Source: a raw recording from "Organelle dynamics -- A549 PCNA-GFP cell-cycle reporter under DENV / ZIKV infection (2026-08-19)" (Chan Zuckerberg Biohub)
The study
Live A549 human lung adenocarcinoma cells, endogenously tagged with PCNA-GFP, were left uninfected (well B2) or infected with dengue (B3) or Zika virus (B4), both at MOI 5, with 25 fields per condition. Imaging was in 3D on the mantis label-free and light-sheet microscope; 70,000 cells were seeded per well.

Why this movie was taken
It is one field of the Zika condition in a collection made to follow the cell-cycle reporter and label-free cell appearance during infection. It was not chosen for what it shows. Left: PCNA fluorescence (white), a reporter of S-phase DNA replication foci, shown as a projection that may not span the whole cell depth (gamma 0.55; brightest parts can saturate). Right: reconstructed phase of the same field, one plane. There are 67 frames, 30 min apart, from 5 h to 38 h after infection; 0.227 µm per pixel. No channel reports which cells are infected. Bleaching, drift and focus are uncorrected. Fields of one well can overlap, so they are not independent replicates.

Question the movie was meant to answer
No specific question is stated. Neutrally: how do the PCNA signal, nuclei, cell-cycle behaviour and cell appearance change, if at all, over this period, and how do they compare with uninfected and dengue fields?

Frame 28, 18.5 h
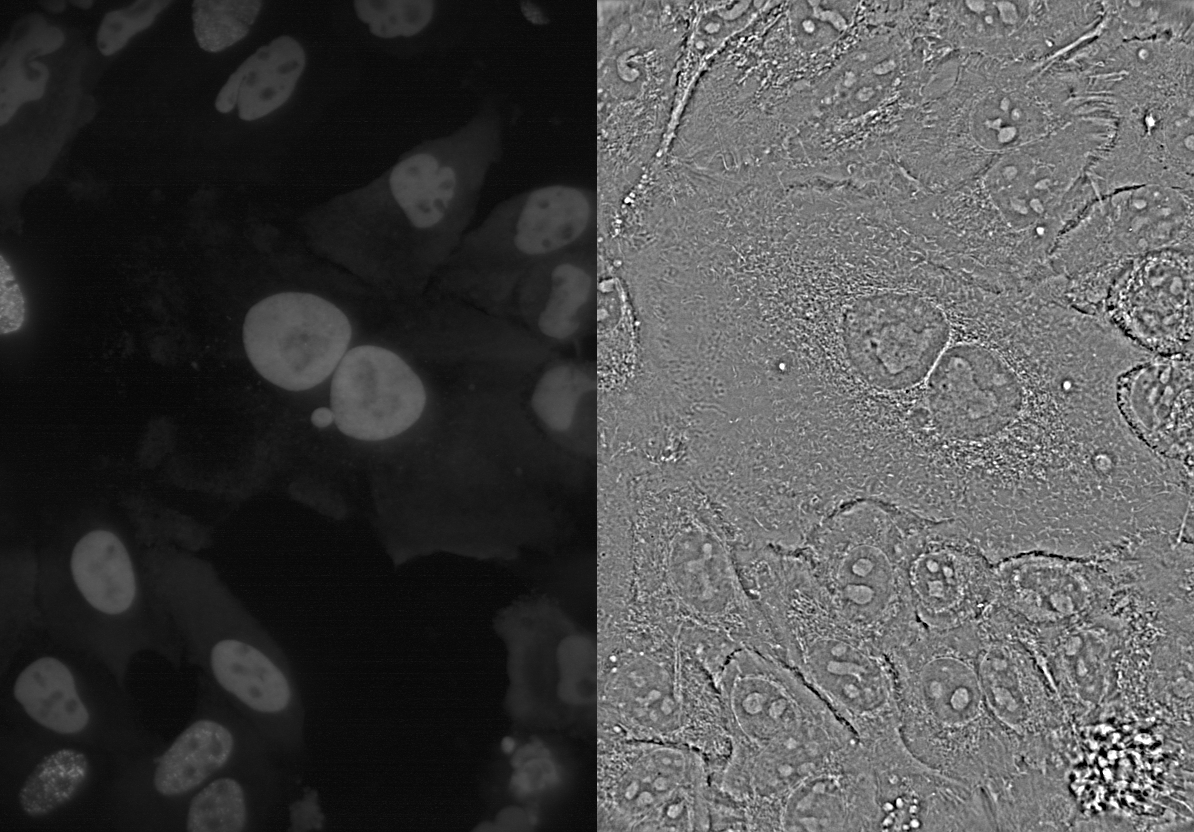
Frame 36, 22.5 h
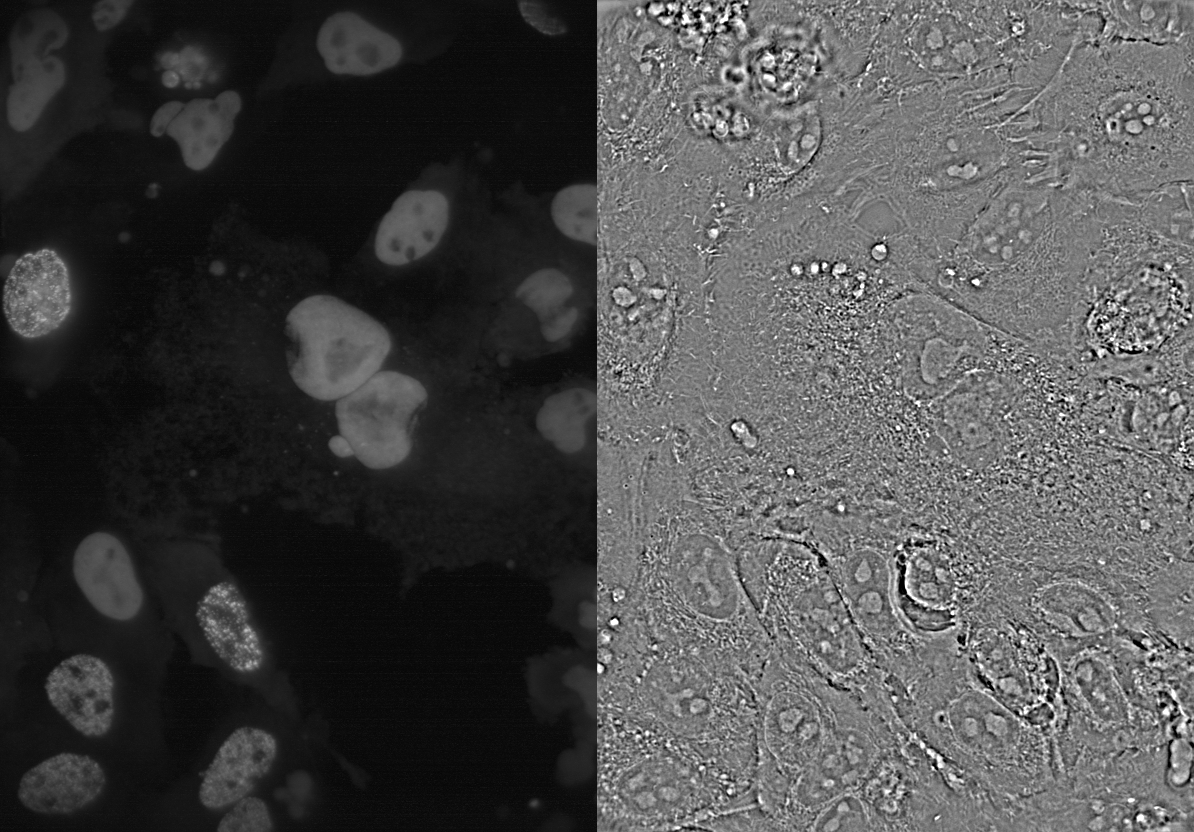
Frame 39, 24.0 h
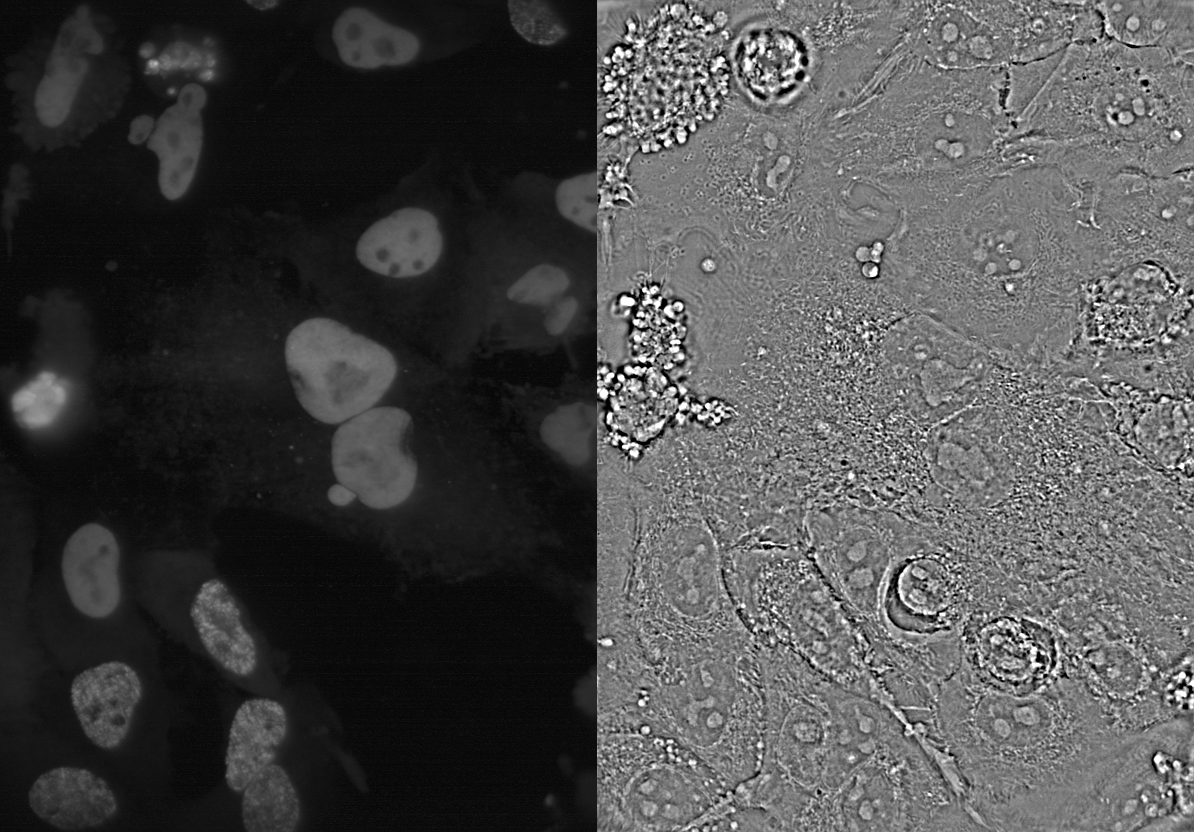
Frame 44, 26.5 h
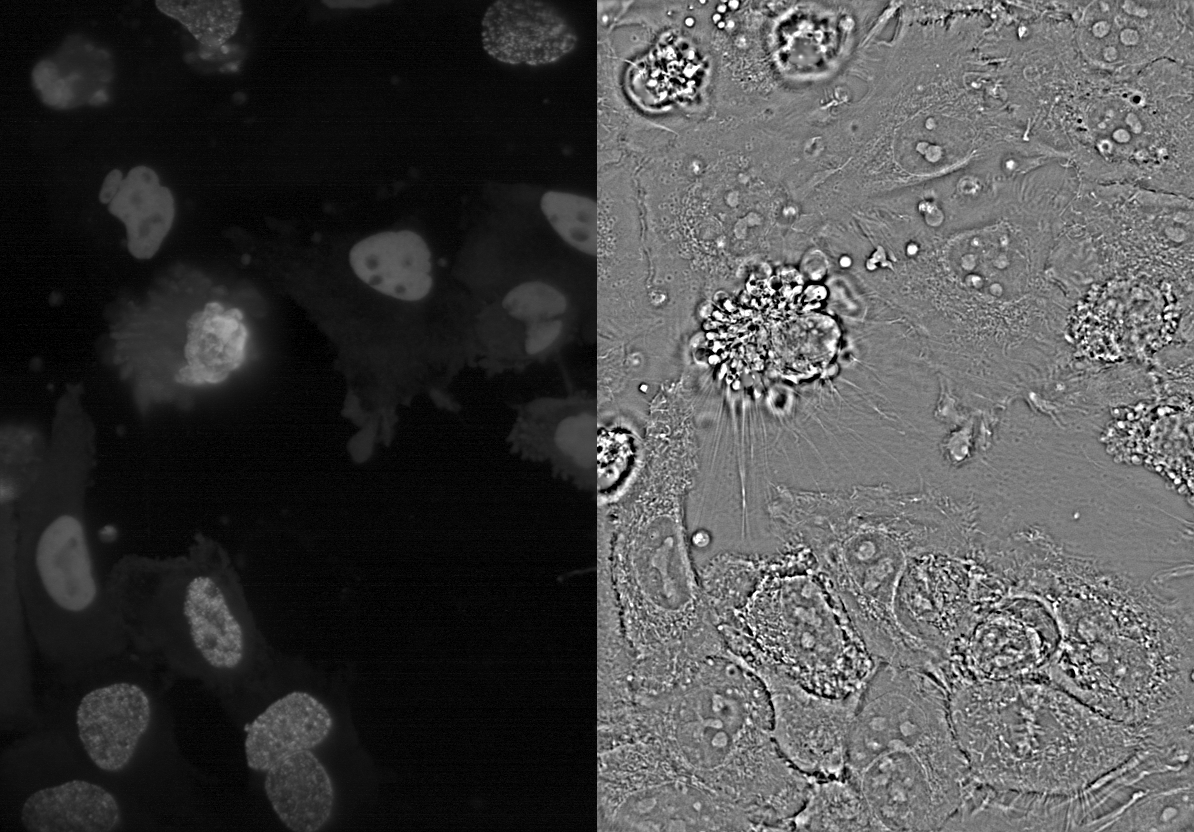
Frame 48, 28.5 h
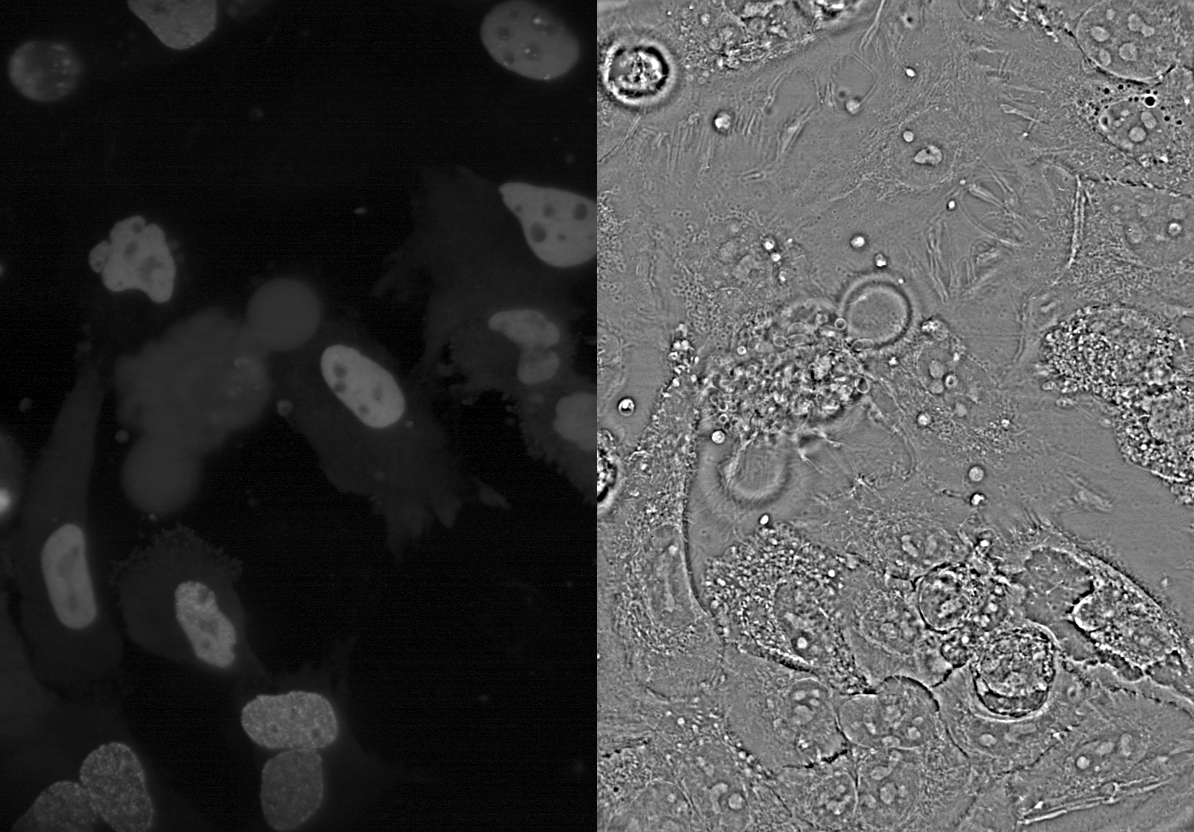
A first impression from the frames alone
Both giant nuclei notch while the pair rotates, hours before collapse. The axis joining the nuclei barely turns from 5 to about 19 h. By eye it then swings roughly 50 degrees by 25.5 h, from oblique to nearly vertical. Notches appear on the outward faces of both nuclei over the same hours (20.5-22.5 h), and the nuclear rims and nucleoli lose phase contrast. The cell collapses at 26-26.5 h. Joint rotation plus mirrored indentation suggests the whole perinuclear cytoskeleton or ER was being remodelled, rather than each nucleus failing alone. A single juxtanuclear compartment would not easily indent two opposite faces. The notes describe the notches but not the rotation. It could be an early pre-death state, viral remodelling, or contraction of the cell moving the pair.

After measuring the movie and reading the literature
Twin nuclei dent and shift before cell collapse
In one giant two-nucleus cell in a Zika-treated well, both nuclei became dented about six hours before the cell collapsed, and the line joining them swung round although neither nucleus turned with it, so the pair shifted past each other instead of rotating as one block.

What could not be tested comes first: no label shows infection, ER, cytoskeleton or viral RNA, the 3D stack is unavailable, no uninfected giant binucleate cell was found, and the event was seen in one cell of one field (0 of 5 other movies).

Within that limit the event is real. The axis joining the two giant nuclei wavers between 26 and 39 degrees for 15 h. At 20.0-20.5 h both nuclei acquire a dent on their far sides and the axis begins to swing, reaching 83 degrees at 25.5 h; dents deepen to about 3 um. The cell is shrunken at 26.0 h and rounded at 26.5 h.

The first reading of joint rotation fails. A block turning as one would carry its nuclei round by 47 degrees. Neither did so: nucleus A's interior stays near its starting angle, and nucleus B's micronucleus shifts 18 degrees the other way. The same registration recovered synthetic turns and the known turning of an uninfected giant nucleus, so it can see rotation. B's interior pattern suggests a larger counter-turn, but it matches poorly, especially in phase, and I no longer claim a size. The nuclei therefore shifted past each other, first crowding and then separating. The dents faced outward only at onset and later lay on the flanks. Rim contrast in phase fell locally; nucleolar contrast did not.

Several results count against a special reading. Turning is ordinary: an uninfected giant nucleus that stayed intact turned 47 degrees in 6 h, and uninfected close pairs re-oriented by up to 37 and 55 degrees, the latter with gaps. Notched nuclei occur without virus; one control field nearly matches the Zika fields (0.28 against 0.32-0.35), and one uninfected giant shows a late concavity near the field edge. The fluorescence projection could exaggerate dent depth, shrinkage and sliding if the nuclei tilted.

Bean-shaped nuclei beside a Zika compartment by 24 h are already published, as are perinuclear cytoskeletal gathering and multiple converging ER clusters. I favour viral or cytoskeletal remodelling with contraction (about 50%) over virus-independent contraction before death (about 33%), and one cell cannot decide. The source record does not mention the event. What is left is the order of events in a single cell: paired, opposite denting and a swing the nuclei do not share, six hours before collapse.

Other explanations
(a) Virus-independent pre-death contraction or loss of adhesion: about 33%. For: crowding, projected shrinkage, separation, collapse. Against: dents begin about 6 h earlier, while the cell is broadly spread. The single cell cannot separate this from the best reading.
(b) Ordinary nuclear movement coinciding with unrelated dents: about 10%. For: equal rotation in surviving uninfected nuclei. Against: the axis held for 15 h and then moved together with the dents.
(c) Tilt or partial depth coverage as the main cause: about 5%. For: only a projection is shown, and the notches hold dim residual signal. Against: the micronucleus shifts round B by 18 deg and the centres move apart. Tilt could still inflate notch depth, area change and apparent sliding, and may explain B's poor pattern match.
(d) A neighbour pressing: about 2%; cells and an edge lie close at 21.5-22.5 h, but two opposite faces are dented.
(e) Drift, focus or repeated frames: excluded as the full cause; a shift cannot change an angle, 67 of 67 frames are distinct, and the neighbour's rim contrast is steady.

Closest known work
Nearest: PMC8699624 (opened at matching passages). Same: in Zika infection most ER gathers into one compartment beside the nucleus in 79% of infected cells at 24 h, and the nucleus is typically a concave bean. Differs: compartment stained; no paired notches, two-nucleus time course or shifting nuclei in the passages read. Left as new: only the order of events in one binucleate cell (paired, antipodal dents with an axis swing the nuclei do not share).
PMC10754076 (opened at passages): live Zika ER clusters merge and converge at the nucleus; nuclear shape not covered in the passages read.
PMC10766649 (opened at passages): SUN2-dependent perinuclear gathering of the cytoskeleton; no nuclear rotation in the passages read.
PMC13517270 (opened at passages): NS3 alone builds a compartment-like structure; no match for the indentation terms searched.
Searches on nuclear rotation and binucleate cells found nothing closer; open papers only.

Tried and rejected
My first report said the micronucleus moved from 150 to 112 deg. That was wrong: 112 was the cleft beside it; tracked directly it goes from 149 to 131 and is lost from 25.0 h. I also quoted 40-60 deg of counter-turn for B in both channels: a check summed small steps with a limited search and an unnormalised score, and a check did not support the phase half. Rigid rotation: rejected, 0 of 2 nuclei. Nucleolar contrast loss: not measurable. Outward notches throughout: true only at onset. Rotation as a death sign: rejected by controls. A check mixed contact and micronucleus concavities with notches, so a check replaced it (its 7-10 um entries, and smaller ones at the micronucleus, are not notches). Survey a check returned nothing and was rerun; it samples the same nuclei repeatedly and may include dying or mis-split ones.

